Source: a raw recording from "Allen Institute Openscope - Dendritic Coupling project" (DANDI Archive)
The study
Awake, head-fixed mice, free to run on a wheel, watch Gabor-patch sequences or natural movies while a dual-beam two-photon mesoscope records two depths of a visual area at once. It asks whether coupling between apical dendrites and cell bodies depends on how well visual input matches predictions.

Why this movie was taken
It is one recording of many, not chosen for what it shows, and may be uneventful. Female mouse 698808 (Rbp4-Cre;Camk2a-tTA;Ai93, 111 days old), primary visual cortex; GCaMP6f in layer 5 pyramidal neurons brightens as calcium rises with activity. Left: nominal depth 8 um, aimed at apical dendrites. Right: 344 um, aimed at cell bodies. Bright cells may ghost at the same spot in the other panel. Blank screen 0 to 9.9 s, then regular Gabor sequences ('rotate' block) to 50.1 s: four 0.3 s images and a 0.3 s blank, every 1.5 s, no violations. Mean running speed per 2.5 s (cm/s): 11 33 38 45 52 38 47 44 33 29 52 44 8 24 27 22 3 8 9 4. Excerpt of 160 frames, each averaging 3 raw frames (9.5 Hz), about 0.31 s apart, which blurs fast events; motion-corrected and denoised by the authors. Contrast is fixed separately per panel (gamma 0.7). Scale not recorded; orientation may be rotated or mirrored.

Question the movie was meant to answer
How, if at all, does fluorescence in each plane vary over time, across the visual stimulus and running?

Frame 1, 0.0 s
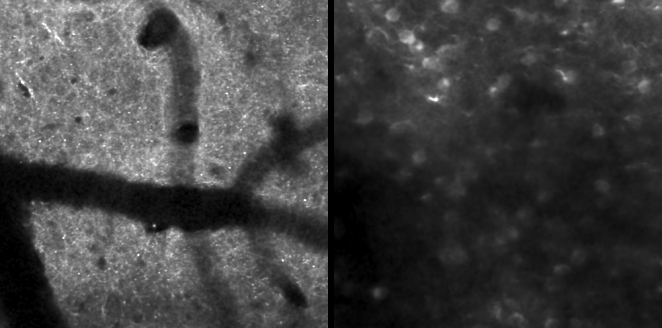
Layer 5 pyramidal neurons span the cortex: each cell body sends an apical dendrite up to branch as a tuft in layer 1. Sensory input arrives largely on the basal and proximal dendrites, while the tuft receives much long-range feedback. In other work, back-propagating spikes and local dendritic calcium spikes link the two compartments, and running shifts V1 gain. Here GCaMP6f reports calcium at both ends as predictable Gabors follow a blank screen, so this block should show regular drive rather than responses to violations.

In the shallow plane, the tufts form a dense, finely speckled neuropil with a few resolvable bright dendrite segments. Pial vessels cut through it as dark trunks because blood carries no GCaMP and absorbs light; they probably also shade the deeper tissue.

In the deep plane, scattered somata, some with dimmer centres consistent with indicator kept out of the nucleus, lie among short process fragments. A few cells and one short, very bright process stand out, mostly in the less shaded part of the field.

The screen is blank and the mouse is already running, averaging 11 cm/s over the first 2.5 s. A single frame cannot separate high calcium from strong expression, so this is only the starting point for comparison.

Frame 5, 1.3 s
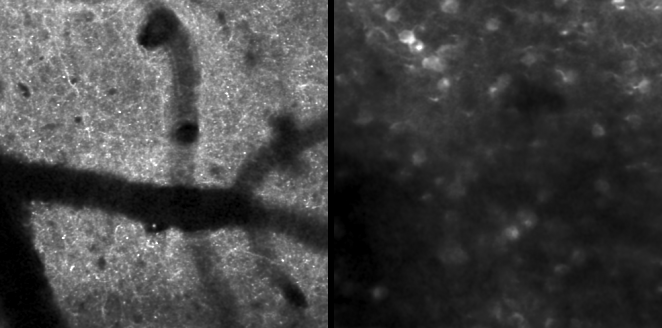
Individual layer 5 neurons fire at different moments under the blank screen, while the diffuse layer 1 signal climbs beneath them. One soma in the better-lit part of the deep plane jumps in brightness within a single 0.3 s step, stays high to 0.6 s, then fades without quite reaching its starting level. That fast rise and slower decay fit a brief spike burst, with the tail set by calcium clearance and GCaMP6f unbinding. Its small neighbour brightens later, from about 0.9 s, and two cells deeper in the shaded region light up only at 1.3 s.

The short bright process dims steadily, so its initial glare was largely calcium, not just strong expression. In layer 1, the segments bright at the start fade by 0.3 s, and other thin tuft branches appear at 1.3 s, including one beside a vessel. The neuropil between branches rises across the whole shallow field, by about 5% of its displayed signal by 1.3 s, while the deep background stays flat. Many weakly active tufts or long-range-driven fine processes could add up to this. Structures keep their position and sharpness, which argues against tissue movement. Running may contribute, but shared timing alone cannot link these branches to particular somata.

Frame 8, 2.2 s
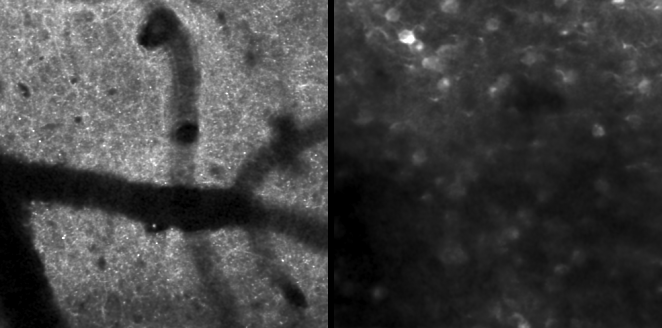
At least one layer 5 neuron now appears to fire strongly enough to load calcium throughout its tuft. At 1.6 s several widely separated layer 1 branches flare together, on both sides of the large vessel. Some, including the long branch that was already faintly active at 1.3 s, have built up over one frame. In the same step, the soma that burst at the start jumps again, more strongly than before. Branches lighting together suggest a shared source, perhaps a back-propagating burst or a tuft-wide calcium spike in one cell. Several cells firing together would look similar, and this soma cannot be traced to these branches.

The branches have lost about half their rise by 1.9 s and nearly all of it by 2.2 s, while the soma is almost undimmed at 1.9 s and still keeps part of its rise at 2.2 s. Calcium transients in layer 5 cells are slower in the soma than in the dendrites [PMC6974354], as expected if thin dendrites, with more membrane per volume, clear calcium faster. A second soma brightens modestly and holds, the shaded pair fades, and the diffuse layer 1 signal falls back. The screen is still blank, so this activity is not Gabor-driven.

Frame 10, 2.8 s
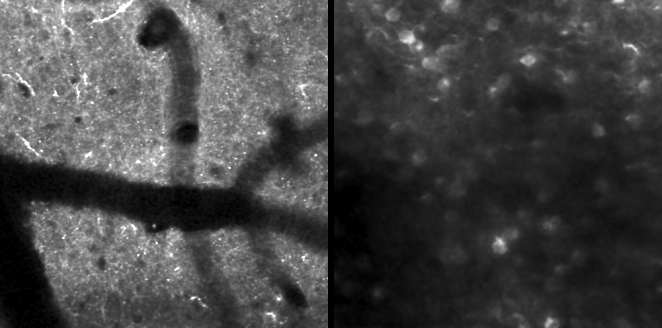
Layer 5 now shows a broad shared event: several neurons become active within about 0.6 s and the diffuse signal rises in both planes. In layer 1, a few tuft segments begin to brighten at 2.5 s. By 2.8 s these and many other branches are strongly lit, on both sides of the large vessel, and the neuropil between them rises too, by about 5% of its displayed signal. The deep background rises with it, by about 8%. In the deep plane, a soma almost invisible at 2.2 s climbs over both steps, a nearby cell follows, and another soma and a short process brighten in the better-lit region. The two-step rise suggests calcium accumulating over repeated spikes or a prolonged dendritic event.

The soma that burst earlier keeps fading, so not every cell joins, and it is an unlikely source for this second tuft flare, which uses different branches from the first. The newly active somata are better candidates by timing, but no connection is visible. Running speeds up to an average of 33 cm/s in the bin starting at 2.5 s, so arousal or motor-related input may contribute; the blank screen cannot explain the onset.

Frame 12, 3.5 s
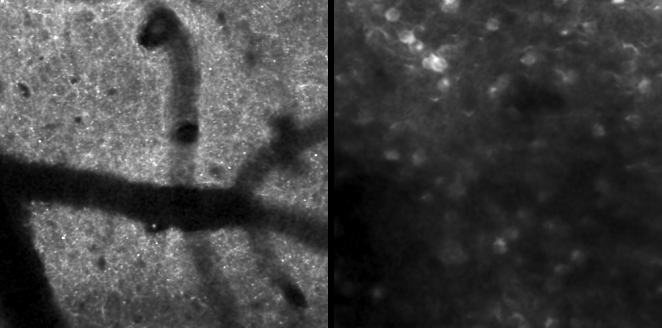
The shared layer 5 event ends within a few hundred milliseconds, and activity passes to different cells. The tuft branches that flared together are almost all back in the neuropil by 3.2 s. Only part of the longest branch still glows faintly, and that is gone by 3.5 s. The somata and short deep process that rose with them fade more gradually over both steps, and several remain above background at 3.5 s, again consistent with slower calcium clearance in thicker compartments.

At 3.5 s a soma touching an already visible neighbour in the better-lit region brightens abruptly, probably after a burst of spikes. A cell deeper in the shade, barely detectable at 3.2 s, also rises. No comparable tuft flare accompanies them. Their bursts may not have loaded the tuft strongly, or their tufts may lie outside this thin plane. The 33 cm/s running average spans both the flare and the quiet, so it cannot show whether speed contributed to either.

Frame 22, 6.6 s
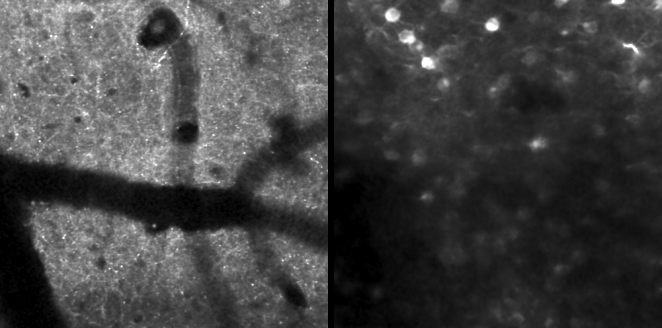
Layer 5 cells take turns firing strongly, while the shared tuft flare does not return. The touching pair stays bright to 4.1 s and then fades. Two widely separated somata in the better-lit region rise together by 5.0 s and reach the top of the display range by 5.4 s. Both then dim smoothly and are still bright at 6.6 s. A large calcium load clearing slowly could produce this; weak continued firing could prolong it. At 6.0 s the other member of the touching pair jumps, showing that these are two independently active neurons. By 6.3 to 6.6 s a nearby soma, the short deep process and a previously dim cell join in.

Layer 1 shows only sparse, brief branches until 6.6 s, when a thin dendrite lights on both sides of the vessel's bend, probably one cell's branch or a local dendritic spike. Strong somatic firing therefore need not coincide with a widespread flare in this thin plane. In other work on V1 layer 5, around 40% of somatic events faded out on the way to the tuft [PMC6974354]. The screen is blank and mean speed rises only from 33 to 38 cm/s, so neither explains the cell-by-cell timing.

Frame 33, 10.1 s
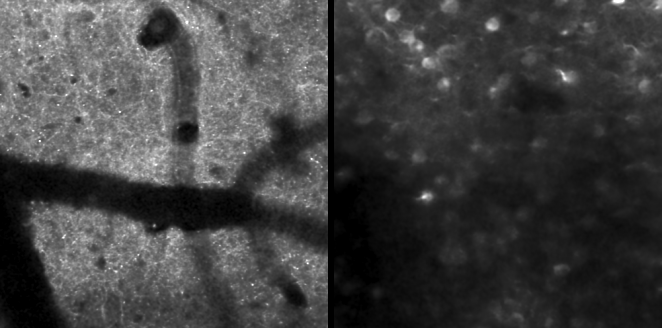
Layer 5 activity keeps passing between cells through the end of the blank period, now with isolated tuft branches active for longer. The somata bright at 6.6 s fade at different rates, and one of the widely separated pair still sits above its resting level at 10.1 s. The thin branch at the vessel's bend peaks at 6.9 s, loses about half its rise by 7.6 s, re-brightens at 7.9 s and is gone by 8.8 s. Because thin dendrites clear calcium quickly, it was probably re-excited by repeated spikes or local dendritic events. The short deep process follows the same course, with a second peak also at 7.9 s, so one neuron might supply both, but the match is only in timing.

Another tuft branch lights by 7.9 s, strengthens at 8.2 s and fades; different branches appear at 8.8 and 9.5 s. Meanwhile, separate shaded somata brighten at 7.9 and 8.2 s.

Gabors begin at 9.9 s. A small shaded soma is already climbing at 9.5 s, peaks at 9.8 s and is falling by 10.1 s, so its burst began under the blank screen. A short bent process with an adjacent cell rises at 10.1 s, just after onset, so stimulus drive is possible for that pair but unproven. No tuft-wide response or step in either plane's diffuse signal marks the onset.

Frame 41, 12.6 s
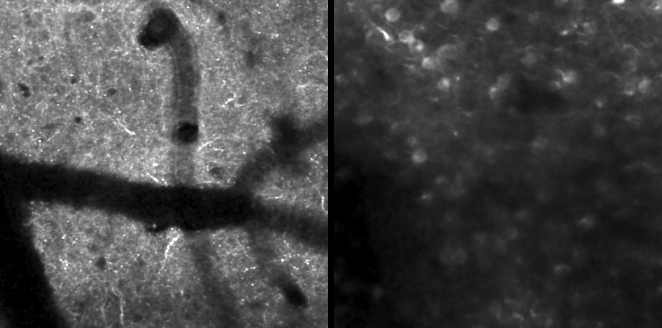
Layer 5 cells respond one after another during the first two Gabor sequences, and then a widespread tuft flare returns with a rise in the diffuse signal of both planes. The bent process and its adjacent cell peak at 10.4 s as the small shaded soma fades. Another shaded soma begins rising at 10.4 s, is brightest at 10.7 s with a stub of process, and decays to a faint glow by 12.6 s, consistent with a burst followed by calcium clearance.

Layer 1 stays quiet through this somatic peak. At 12.3 s a thin process in the better-lit deep region flares, and one small tuft branch lights. By 12.6 s many tuft branches glow on both sides of the large vessel, and the neuropil around them brightens. The deep background rises at the same time, by about 8% of its displayed signal since 12.0 s, and a shaded soma begins to climb, so both depths are drawn in even though no soma is yet strikingly bright. The flaring process and this soma are candidate sources by timing only.

The flare falls around the end of the second sequence, but nothing similar ended the first, and such flares occurred under the blank screen. Mean running of 52 cm/s covers both the quiet and the first branch, so neither factor clearly explains it.

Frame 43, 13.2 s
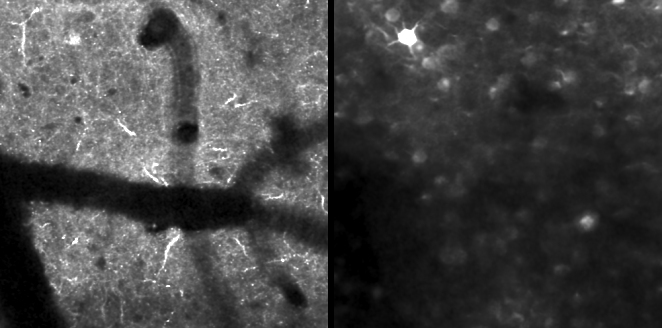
Two layer 5 neurons now fire strongly while the tuft flare grows, the closest match between the compartments so far. By 12.9 s one soma in the better-lit region, only modestly bright before, reaches the display ceiling around a dimmer centre. By 13.2 s that centre is saturated too, and several basal dendrites glow, consistent with a sustained burst carrying calcium into the dendrites. A shaded soma, already rising at 12.6 s with the first branches, climbs alongside it.

Most flaring tuft branches strengthen at 12.9 s and persist at 13.2 s, when a second set appears farther out on both sides of the large vessel. The later set suggests another cell joining. The round patch in layer 1 is probably the bright soma's ghost.

The shaded soma follows the flare's time course most closely. The bright soma is a less certain source: it also burst strongly at 0.3 and 1.6 s, and these branches stayed near baseline then, although the present burst is stronger and may reach farther into the tuft. The flare preceded the bright soma's rise, so tuft input could have promoted bursting there, but unrelated cells would give the same order. The flare also began before the third sequence, due at about 12.9 s, and the diffuse signal, at its peak in layer 1 at 12.9 s, is already falling in both planes by 13.2 s.

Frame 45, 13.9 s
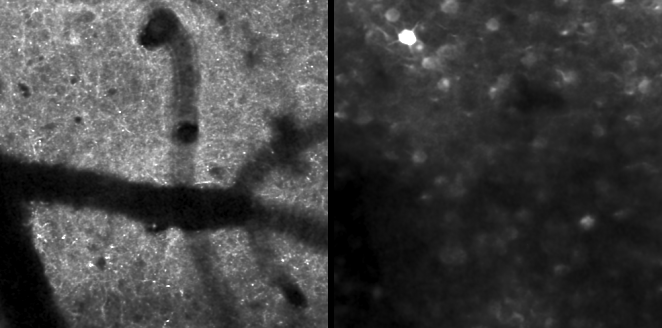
The shared tuft event ends as calcium clears from layer 1 faster than from the cell bodies. Nearly all lit branches, in both the early and later sets, weaken together by 13.6 s and sink into the neuropil by 13.9 s, with only faint remnants beside the large vessel. The common decline suggests that the drive stopped at about the same time across branches, whether they belong to one cell or several.

The very bright soma still sits at the display ceiling, but its basal dendrites dim by 13.9 s and its ghost in layer 1 becomes hard to distinguish. Because the ghost was below the ceiling, its loss suggests that somatic calcium is already falling, hidden by saturation. The shaded soma fades gradually too, so the persistent glow need not mean continued firing.

The flare dies while third-sequence Gabors should still be showing, so it does not simply follow stimulus presence. Running averages 38 cm/s, too coarsely to explain the ending.

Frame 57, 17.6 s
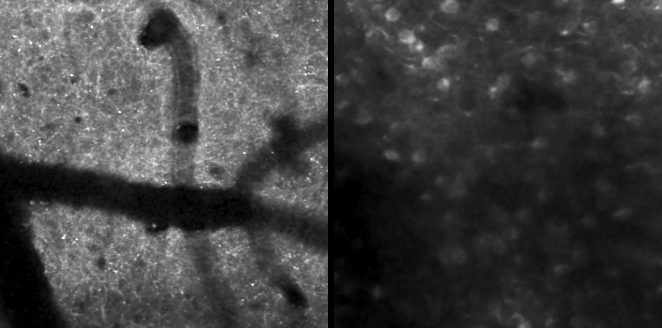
Layer 5 activity settles into sparse, brief events as calcium clears from the previous burst. The very bright soma drops below the display ceiling at 14.2 s and dims smoothly, halving about every 0.9 s, until by 17.6 s it is close to its level before the burst and its basal dendrites have faded. This fits the earlier reading that saturation hid a decline. Such a slow fall probably reflects a heavy calcium load after the burst, although weak continued firing could prolong it. The shaded soma active alongside it is nearly gone by 15.1 s.

A different soma, barely visible at 13.9 s beside a steady neighbour, is bright by 14.5 s and decays to a lingering glow, as after a single burst. At 14.5 s short layer 1 branches also light near the vessel fork and the large vessel's edge, and another appears at 16.4 s; each is brief and local.

The 14.5 s onsets fall close to the fourth sequence, due at 14.4 s, but nothing comparable recurs around 15.9 or 17.4 s. Running averages 47 cm/s during the quieter later period, so fast running alone does not evoke tuft-wide flares.

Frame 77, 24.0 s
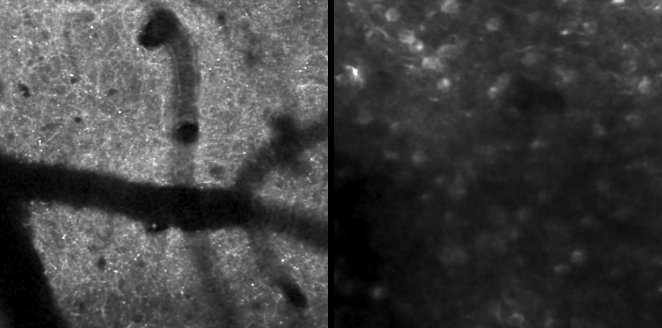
Layer 5 firing stays sparse, and the two planes are active at different moments. By 20.8 s two widely separated shaded somata flare, probably from spike bursts, with no matching rise in the tufts. They rise in the same steps and decay alike, each keeping roughly a quarter to a third of its rise at 21.7 s, as expected from similar calcium loads after brief bursts. One of them is the previously dim cell that joined in at 6.6 s. The lingering glow from the cell active at 14.5 s, beside its steady neighbour, also fades away.

In layer 1, short branches light near the vessel fork at 18.6 s. At 23.0 s a beaded branch flares as an extension of a steadily bright segment and is gone by 24.0 s. This probably reflects a local dendritic event or one cell's spikes. A soma with a short process in the better-lit deep region then flares at 23.6 to 24.0 s, while a shaded soma rises modestly.

The 20.8 and 24.0 s activity falls within Gabor sequences, but different cells take part and most sequences pass without it, so no reliable stimulus locking is evident. Running slows from 44 to 29 cm/s without an obvious population-wide change.

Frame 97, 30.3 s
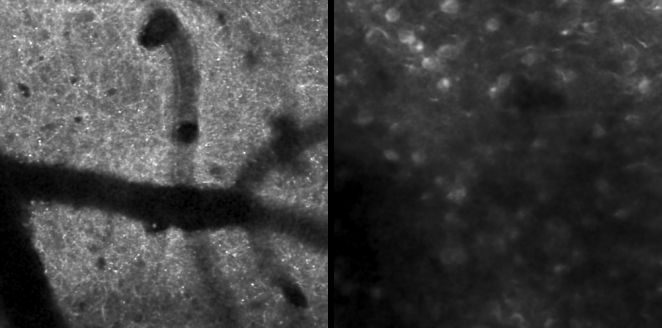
Layer 5 cells keep firing one at a time, and a modest multi-branch tuft event returns. The soma and process that flared at 24.0 s are nearly dark by 24.9 s, while another soma, dim beside a steady neighbour, has become bright. It then fades smoothly to a faint glow by 30.3 s, suggesting a burst with a large calcium load, perhaps prolonged by weak firing. It is probably the cell that burst at 14.5 s. A shaded soma flares at 28.0 s and is dim by 29.3 s, when a neighbour rises instead.

In layer 1, short branches light at 26.2 s, and a different one across the large vessel at 28.0 s. By 29.3 s several separated branches on one side of that vessel glow together, then are gone by 30.3 s. They could belong to one cell or several; no strong somatic flare accompanies them.

The bright soma's onset falls near the sequence due at 24.9 s but does not repeat at later ones. Running averages 52 then 44 cm/s without a population-wide rise; its drop to 8 cm/s is only beginning.

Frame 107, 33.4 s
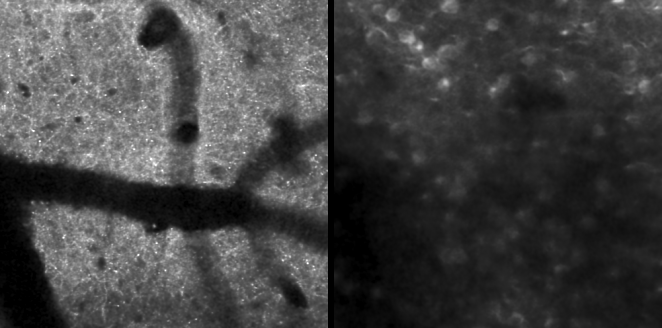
Separate sets of tuft branches fire in quick succession while the animal runs slowly, and strong layer 5 firing then lapses. At 30.6 s short dendrites beside the vessel's bend and a short process in the deep plane flare together and hold to 30.9 s. By 31.2 s the branches are nearly gone while the deep process is only partly dimmed. This process lies just beside the one active around 6.6 s and has a different course, and the layer 1 branches differ too, so this is a new pairing rather than a repeat. One neuron could supply both, though no connection is visible. At 31.5 s different branches near the bend light up, including a thin one crossing the vessel, and dim at 31.8 s with no fresh rise in the deep process. This could be another cell or an event confined to those dendrites.

No soma bursts strongly; several shaded cells active at 30.3 s sink toward background as calcium clears, and few branches are lit from 32.5 s.

Running averages only 8 cm/s until 32.5 s, so fast running is not needed for tuft events. The flare is already strong at 30.6 s, before the sequence due at 30.9 s, so that onset did not start it. The diffuse signal in both planes does swell slightly after that onset, peaking near 31.5 s, but does not after the one due at 32.4 s.

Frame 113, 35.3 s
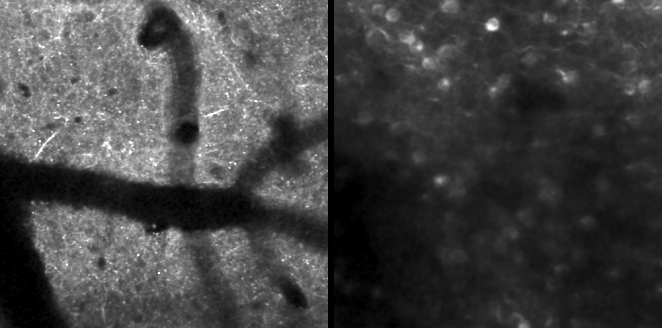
Layer 5 activity recovers from the lull in two steps: a broad rise with somatic firing first, then a multi-branch tuft event. By 33.7 s the diffuse signal is up across both planes, by about 4% of its displayed level in layer 1 and 8% in the deep plane since 33.1 s. A short bent process with its adjacent cell and a separate shaded soma brighten together, peak at 34.0 s and fade. The process is probably the one that flared at 10.1 s, but the soma is a different cell from the one active then, so this is not the same group recurring. The diffuse signal and both of these elements already edge up at 33.4 s, before the sequence due at 33.9 s, so Gabor onset did not start the rise.

A soma in the better-lit region then jumps at 34.7 s and is near the display ceiling by 35.0 s. Separated branches flare only at 35.0 s, on one side of the large vessel, and persist to 35.3 s with another thin segment clearer. A cell at the edge of the deep field rises with them. Either cell could contribute, but the bright soma leads, whereas at 12.6 s the branches led the bright soma, so no fixed sequence links the planes. The bright soma's stronger burst at 5.4 s also left these branches dark, which counts against it.

Mean running recovers from 8 to 24 cm/s, so arousal could contribute, though speeds this coarse cannot time it.

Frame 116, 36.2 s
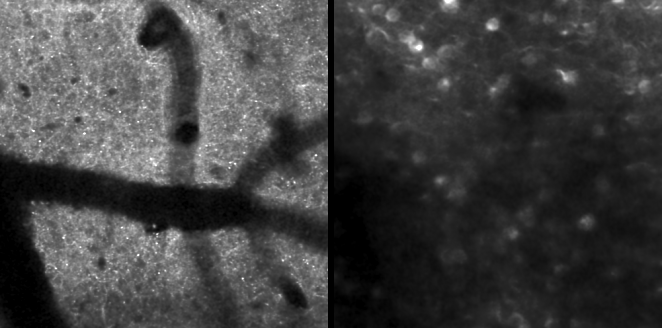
Tuft activity shuts off while firing passes among the cell bodies, so the planes separate again. Nearly all the tuft branches lit at 35.3 s have sunk into the neuropil by 35.6 s, leaving one short segment beside the vessel below its bend that fades next. The bright soma declines more slowly, as expected for a larger calcium store.

At 35.6 s the short bent process re-fires together with the same shaded soma that peaked with it at 34.0 s, and a second shaded soma joins. This repeat within two seconds suggests shared input to the process and that soma. The partner soma falls at once; the other holds to 35.9 s and then fades, probably after a longer burst. Different cells take over by 36.2 s: another shaded soma, a soma at the field's edge and one in the better-lit region, with no matching tuft flare. The diffuse signal of both planes falls from 35.6 s as the shared activity ends.

The 35.6 s rise follows a sequence due at 35.4 s, so visual drive is possible for those cells, but the bent process's earlier rise preceded its sequence. Running averages 27 cm/s, little changed.

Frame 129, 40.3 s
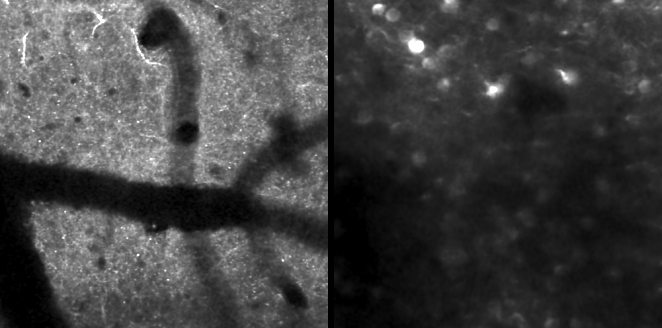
Layer 5 first settles as calcium from the earlier bursts clears, then several neurons and tuft branches become strongly active together. A soma in the better-lit region peaks at 37.2 s while one short branch lights beside the vessel's bend; other cells lit at 36.2 s fade by 38.4 s. Beneath this, the diffuse signal of both planes swells and falls after the sequences due at 36.9 and 38.4 s, peaking 0.3 to 0.7 s after each onset. A weak visual response spread over many processes would fit. In other work, V1 neuropil responds to gratings more reliably than single cells [PMC5519560]. By 39.1 s a second soma reaches the display ceiling, probably after a spike burst, and a small process near the field's edge lights briefly; the tufts stay quiet.

That second soma has partly dimmed by 39.7 s and is saturated again at 40.3 s, which suggests another burst before its calcium cleared. Three separated layer 1 branches, dark at 39.7 s, flare at 40.0 s, before that second burst. In the same step the soma active at 37.2 s, a soma whose short dendrites fill with calcium, and the bent process with its adjacent cell all rise. The branch at the bend was the one lit at 37.2 s, so the soma that fired both times is the better candidate source.

The flare and diffuse swell follow a sequence due at 39.9 s, so visual drive is possible, though most sequences brought no such tuft flare. Mean running falls from 22 to 3 cm/s around this time, so rising speed is an unlikely cause.

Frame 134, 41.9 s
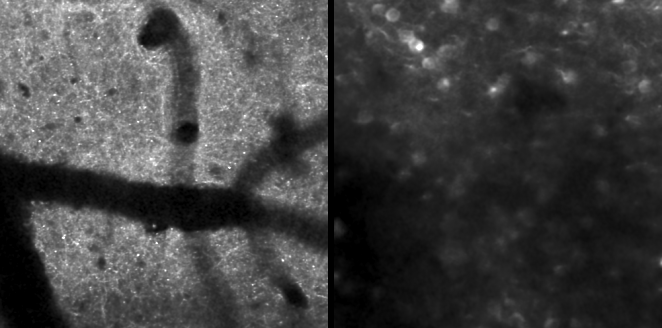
The shared burst ends, with calcium clearing quickly from the tufts and more slowly from the cell bodies, and then the next sequence brings a broad, faint rise in both planes. The three layer 1 branches lit at 40.3 s have almost vanished by 40.7 s, when different short segments appear, including one beside the vessel below its bend. A thin branch at the field's edge outlasts them to 41.0 s, so this is probably a separate, local event.

In the deep plane, the soma with filled dendrites loses their glow and shrinks to a small bright core. The saturated soma fades from 41.0 s to reveal a compact bright spot at one side, perhaps an overlapping neighbour. Firing passes to another process and its adjacent soma, which rise at 40.7 s and fade after 41.0 s, while a shaded soma lights only briefly.

After the sequence due at 41.4 s few cells flare, apart from a brightening cell at the deep field's edge. The diffuse signal, however, rises across the whole field from its low at 41.0 s to a peak at 41.9 s, by about 6% of its displayed level in layer 1 and 10% in the deep plane. Tissue structures keep their sharpness and the vessels stay dark, so many weakly driven dendrites and cells are the likely source. This strengthens visual drive of the population without showing that it caused the 40.3 s burst, which occurred with running averaging just 3 cm/s.

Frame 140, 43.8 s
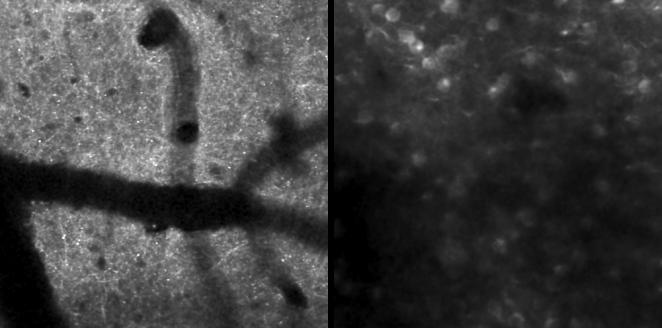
A multi-branch tuft event coincides with the rise of a shaded soma, a possible but weak candidate for its source. Three separated dendrites on one side of the large vessel are faintly visible at 42.9 s and flare strongly at 43.2 s, with fainter threads across the vessel. All weaken by 43.5 s and have nearly sunk into the neuropil by 43.8 s. The soma brightens at 43.2 s, holds to 43.5 s and still glows weakly at 43.8 s. If the panels are aligned, it lies laterally among the branches, as expected of a tuft spreading above its cell body. A bursting cell with a back-propagating or tuft-wide calcium spike would fit, though no trunk is visible. Against this, the same soma fired more strongly at 2.8 s while these three dendrites stayed dark, so another cell may own them, or that burst failed to reach them.

The remaining somata mostly fade, including the compact bright spot and the cell at the field's edge. The onset coincides with the sequence due at 42.9 s, but the previous one evoked no such branch event. The diffuse signal also peaks near 43.2 s, only slightly in this cycle, and then drops in both planes to 43.8 s. Running averages just 8 cm/s, so fast running was not required.

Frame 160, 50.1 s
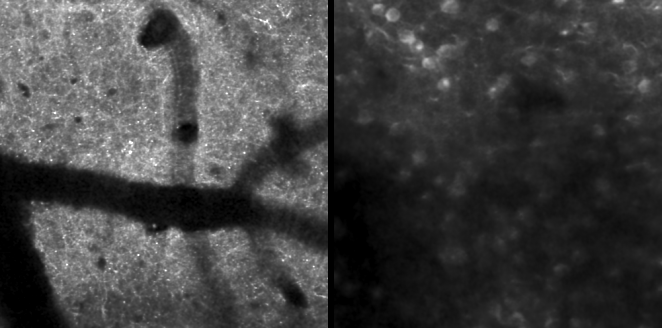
Layer 5 calcium falls toward its resting pattern, with isolated bursts, before a multi-branch tuft event ends the recording. The shaded soma that accompanied the 43.2 s flare fades. One soma in the better-lit region is brighter at 44.4 to 44.8 s and dimmer by 46.0 s. A neighbour, the cell that fired at 37.2 and 40.0 s, comes near the display ceiling at 49.2 s and has mostly decayed by 50.1 s. This time no branch at the bend lights with it, so its firing does not always show in this tuft plane.

In layer 1, short branches beside the vessel's bend are lit at 47.6 to 47.9 s and fade; the short deep process from the blank period then flares at 48.2 to 48.5 s without its former partner branch. At 50.1 s several separated dendrites glow, including a branching one at the field's edge, without a matching strong soma. Some of them had been lit at 35.3 s. In other work almost every tuft event was also seen in the soma [PMC6974354], so a cell outside the deep plane is more likely than a local dendritic spike.

With running averaging 9 then 4 cm/s, tuft events clearly do not need fast running. Across the recording, individual cells and branches fire sparsely without reliable locking. From about 30 s, though, the diffuse signal of both planes rises after most sequence onsets, on average by about 1.5% of its displayed level in layer 1 and 3% in the deep plane. Earlier sequences gave no detectable rise.

